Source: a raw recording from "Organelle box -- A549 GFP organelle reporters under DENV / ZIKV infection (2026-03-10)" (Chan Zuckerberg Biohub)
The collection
Live A549 human lung adenocarcinoma cells, each well carrying one GFP-tagged organelle marker (NPM1, H2BC21, ACTB, SLC3A2 or G3BP1), were imaged in 3D every 6 hours on a spinning-disk confocal. There were two uninfected replicate wells, one Dengue-virus well and one Zika-virus well per marker. Such a set lets organelle and cell appearance be compared with and without infection.

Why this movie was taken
It is one field of uninfected control well A4, not chosen for what it shows; it may be uneventful. Left panel: GFP-tagged SLC3A2, a plasma membrane marker, as a maximum projection that may not span the cells' whole depth, shown with gamma 0.7; the brightest parts can saturate. Right panel: label-free phase of the same field, one plane, reconstructed from brightfield. Scale 0.353 µm per pixel. Only 4 frames, at 0, 6, 12 and 18 h after the first frame, so cells can move, divide or detach unseen between frames. No virus was added to this well. No correction for bleaching, drift or focus was made. Fields of one well may overlap and are not independent replicates.

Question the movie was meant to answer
In uninfected cells, what do the SLC3A2 signal, cell shape and cell coverage look like over 18 h, and do they change, as a baseline for the infected wells?

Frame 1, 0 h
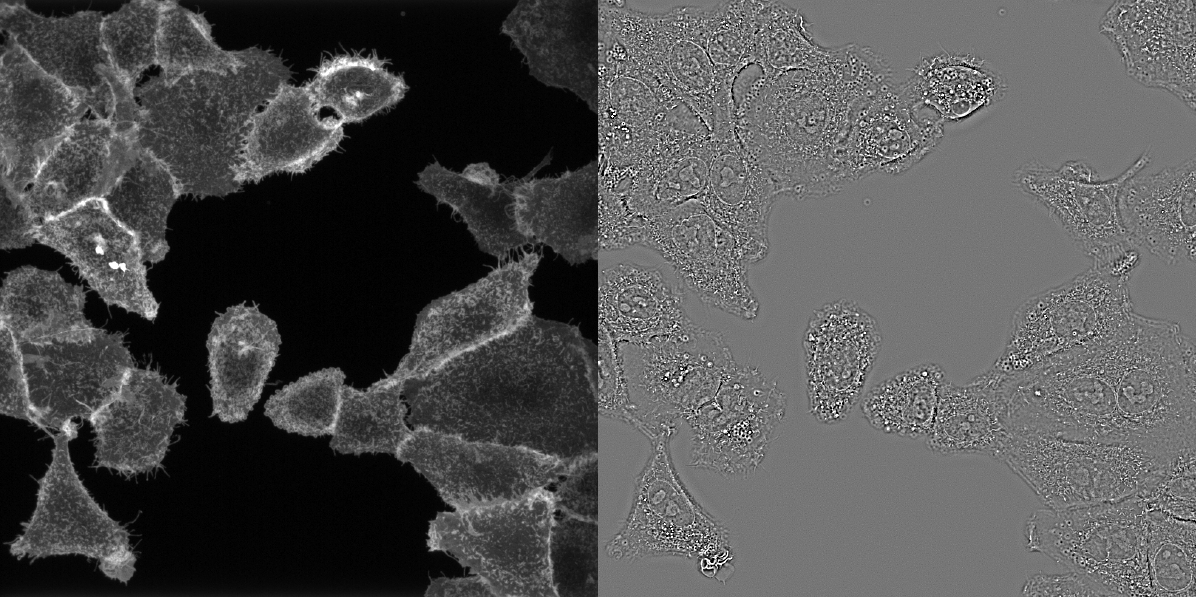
These A549 lung carcinoma cells form epithelial-like islands on bare substrate, and SLC3A2-GFP outlines their plasma membranes. SLC3A2 (CD98hc) is known from other work to carry amino-acid transporters such as LAT1 to the surface and to bind β1 integrins, linking nutrient uptake to adhesion. It normally moves through ER and Golgi to the surface and recycles through endosomes. Dengue and Zika viruses remodel ER membranes and can stress or kill cells, so this virus-free well shows how much shape, coverage and marker distribution drift unaided.

At 0 h the culture is subconfluent but well attached, with islands around a wide open gap and one solitary cell within it. The marker is mostly at the surface: short streaks and dots over the cells are probably microvilli, and free edges bear fine filopodia or retraction fibres. Cell contacts are brightest, as expected where two membranes meet and stand upright in projection. Compact cells look brighter than spread ones, perhaps because their membrane is more folded or expression differs. A few cells hold internal clusters, possibly Golgi or endolysosomal, very intense in one. Phase shows intact nuclei with nucleoli and granular cytoplasm; one large spread cell appears binucleate. No clear mitotic cell is visible.

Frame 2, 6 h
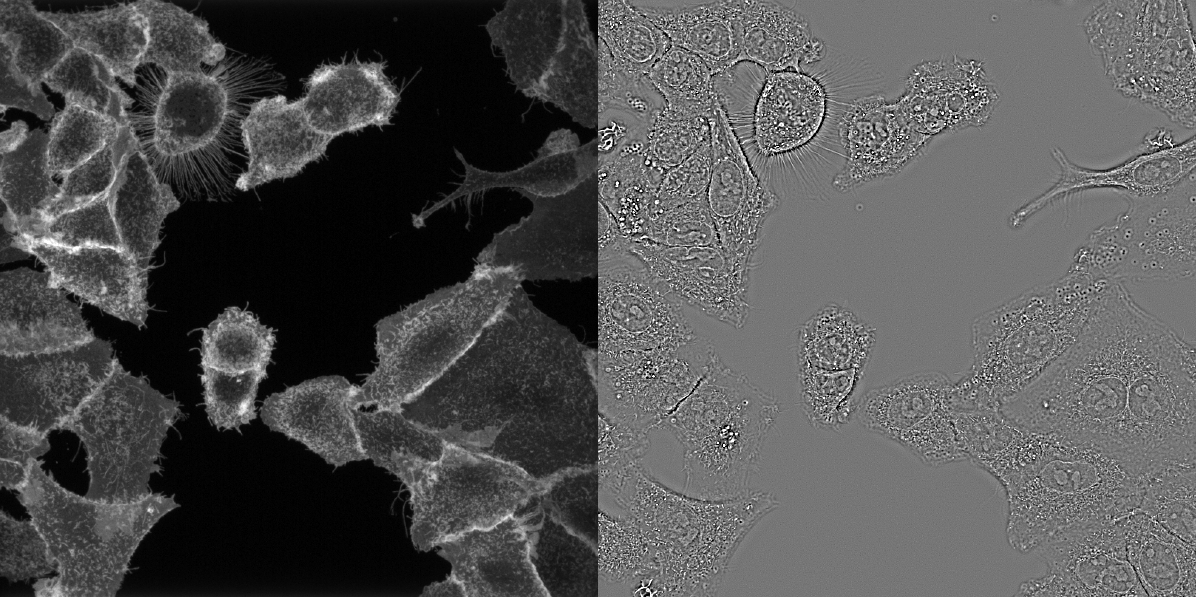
Without virus, these cells are dividing and remodelling their contacts. The solitary cell has probably divided unseen: two nuclei now lie either side of a bright SLC3A2 boundary within much the same footprint, so a daughter pair is likelier than an arriving neighbour. In the upper island, the large spread cell has apparently rounded up, leaving long radial retraction fibres toward its former margin. This suggests mitotic rounding, in which focal adhesions are dismantled while cortical tension rises and the fibres keep the cell tethered. Without visible condensed chromosomes, early detachment or stress remains possible, though no blebbing is evident.

At the lower left, the triangular cell and its neighbour have spread into broader contact, enclosing a small gap, while a cell on the right has become elongated, with a branched protrusion. The very intense internal clusters have largely gone, so that pool was transient, perhaps through trafficking or degradation. Surface labelling persists, and the large gap remains open.

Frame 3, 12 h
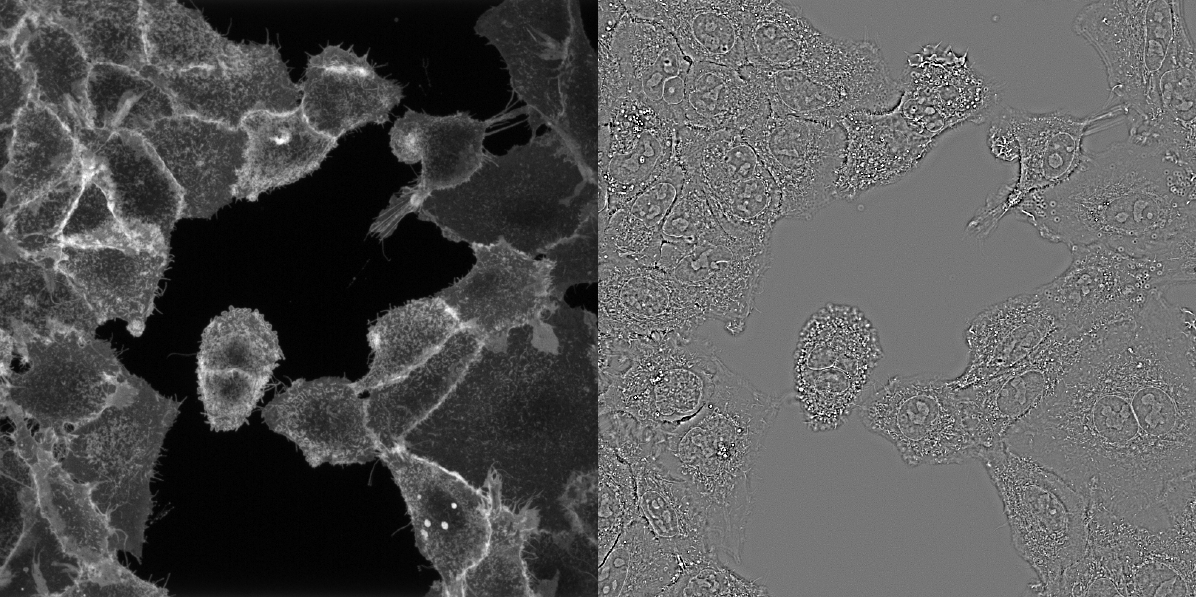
The rounded cell has resolved into tissue, which strengthens the mitotic reading from 6 h. Its taut retraction fibres are gone, and flat cells with intact nuclei fill that spot, two of them probably its respread daughters, although cytokinesis fell between frames. Their spreading relinks the neighbouring pair to the upper island. The small hole at the lower left has nearly closed.

The gap narrows most on its upper right, where a thin, dim neighbour has spread forward; coverage rises from about 61 to 70% of the field. Beside it, the elongated cell has not drawn its protrusion back: the leading tip probably advanced about 15 µm while the nucleus followed by about 35 µm, leaving a compact cell. This fits mesenchymal-type migration, in which actomyosin hauls the body up behind an anchored front.

The solitary pair stays together and has enlarged only about 10%. The binucleate cell keeps both nuclei. A left-island cell at the gap edge, which had one nucleus, now shows two with no SLC3A2 border between them, perhaps nuclear division without completed cytokinesis.

SLC3A2 remains mainly at the surface, but foci have appeared inside other cells: one cluster in the cell pair attached to the upper island and several round spots at the lower right, probably endolysosomal or Golgi pools.

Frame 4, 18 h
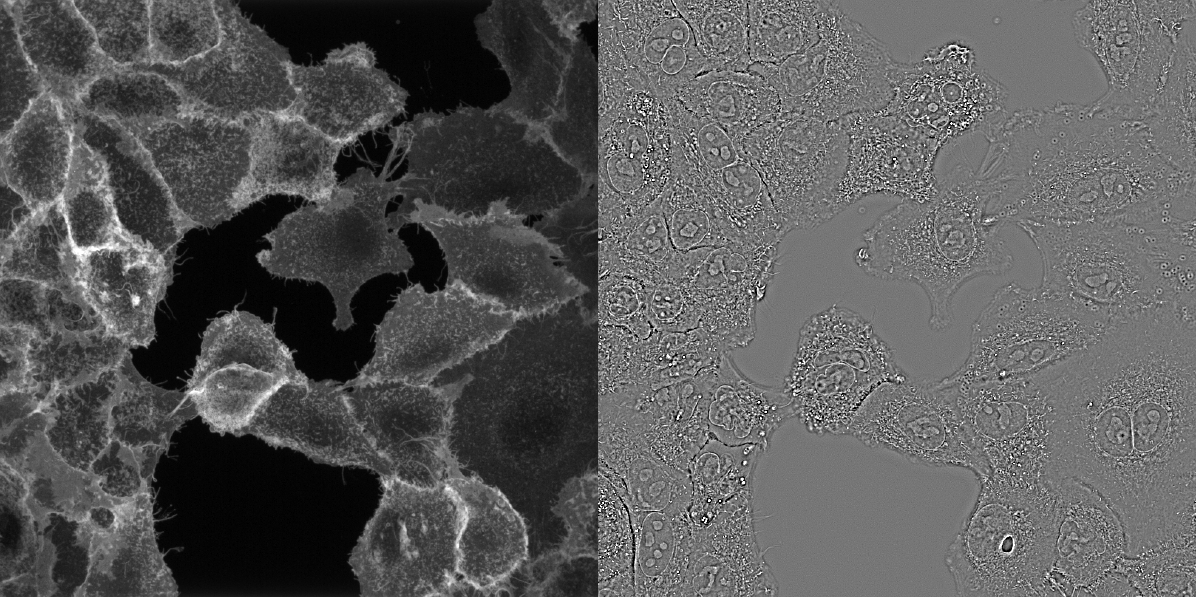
The islands are now joining across the gap, as migrating and spreading cells meet and build contacts. The formerly solitary pair has enlarged by about a quarter and attached on both sides: one daughter shares a bright, SLC3A2-rich border with the right-hand neighbour, while a taut process reaches the left island. Above it, the exploratory cell has probably carried its body a further 40 µm or so inward and flattened, extending several lobes and contacting both flanks. It was already dim before it spread and has barely changed, which suggests low expression or little membrane folding and helps identify it. Together these bridges split the gap into three pockets.

The round internal spots at the lower right are no longer recognizable; elongated signals occupy a cell there, and a cluster has appeared in a left-island cell. Internal marker therefore remains variable, while surface and contact labelling persists. Both cells with paired nuclei keep them. At the lower left some nuclei are now deeply lobed, for which crowding, abnormal division or early damage are all possible.

Over 18 h, this uninfected field gains coverage, from about 56 to 80%, through spreading, migration and probable division, without obvious widespread rounding, detachment or loss of surface SLC3A2. One field cannot establish how much wells normally vary.

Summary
These A549 cells build an epithelial-like sheet by dividing, spreading, migrating and joining contacts, while SLC3A2 stays mostly on their surfaces. From other work, SLC3A2 brings amino-acid transporters to the surface and associates with β1 integrins (PMC10562705), and actomyosin and adhesions govern shape.

At 0 h, islands with SLC3A2-rich contacts surrounded an open gap containing a solitary cell. By 6 h that cell had probably divided, leaving a pair with a bright shared boundary. An upper-island cell had rounded up on radial retraction fibres, and another had a long protrusion. By 12 h flat tissue had replaced the rounded cell, consistent with completed mitosis and respreading; the elongated cell's body had probably moved up behind its advancing front, and a thin neighbour had spread into the gap. By 18 h a cell, probably the same migrating one, had flattened and was touching both flanks, and the pair bridged the islands, so the gap was split into three. Bright internal SLC3A2 pools came and went, whereas surface labelling persisted. Chromosome segregation, cytokinesis and continuous cell paths were not captured.

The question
The movie answers the question partly. In this field, SLC3A2 marks surfaces, fine projections and especially contacts in all four frames, with strong variation between cells and sporadic internal clusters (0, 12 and 18 h). Cell shape is dynamic: compact, spread, elongated and transiently rounded forms all occur (the last clearest at 6 h). Coverage rises from about 56 to 61, 70 and 80%, without widespread rounding or detachment. Three other uninfected fields, from this well and the replicate well, also rise, by 22 to 28 percentage points. Rounding, internal spots, paired nuclei or dim spread cells alone should therefore not be read as infection.

Typical SLC3A2 signal over the cells is nearly unchanged at 18 h here and 12 to 23% higher in the other three fields, so no bleaching-like decline appears. Small trends remain uncertain, because spreading, focus and projection depth are confounded. Four fields at 6 h intervals cannot define normal variation or division and death rates.

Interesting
1. Internal SLC3A2 pools appear irregularly: the intense clusters at 0 h and the round spots at 12 h are faint or no longer recognizable 6 h later. They could be endolysosomal cargo, Golgi pools or reporter aggregates. I am confident they change, but not of their identity. Co-imaging LAMP1 and a Golgi marker every few minutes, with lysosomal inhibition, would test this.

2. A large spread cell on the right keeps two closely apposed nuclei through 18 h, without an SLC3A2-bright border between them. The thin phase line between them is confined to where the nuclei touch, as expected of abutting nuclear envelopes, so two cells are unlikely. A left-island cell apparently goes from one nucleus to two between 6 and 12 h, again without a border and still paired at 18 h, which favours failed cytokinesis there over fusion. I am fairly sure of the first cell and moderately sure of the second, since its division was unseen. DNA content, a junction marker, 3D sections and faster imaging would decide.

3. The probable daughter pair stays compact through 12 h (footprint about 940 to 1,040 µm²), then joins neighbours and reaches about 1,280 µm² by 18 h, without becoming dimmer. Neighbour contact might promote spreading, or age after division might. This is speculative, from one pair. Tracking isolated and island-born daughters on micropatterns, with E-cadherin or β1-integrin blockade, would separate these.

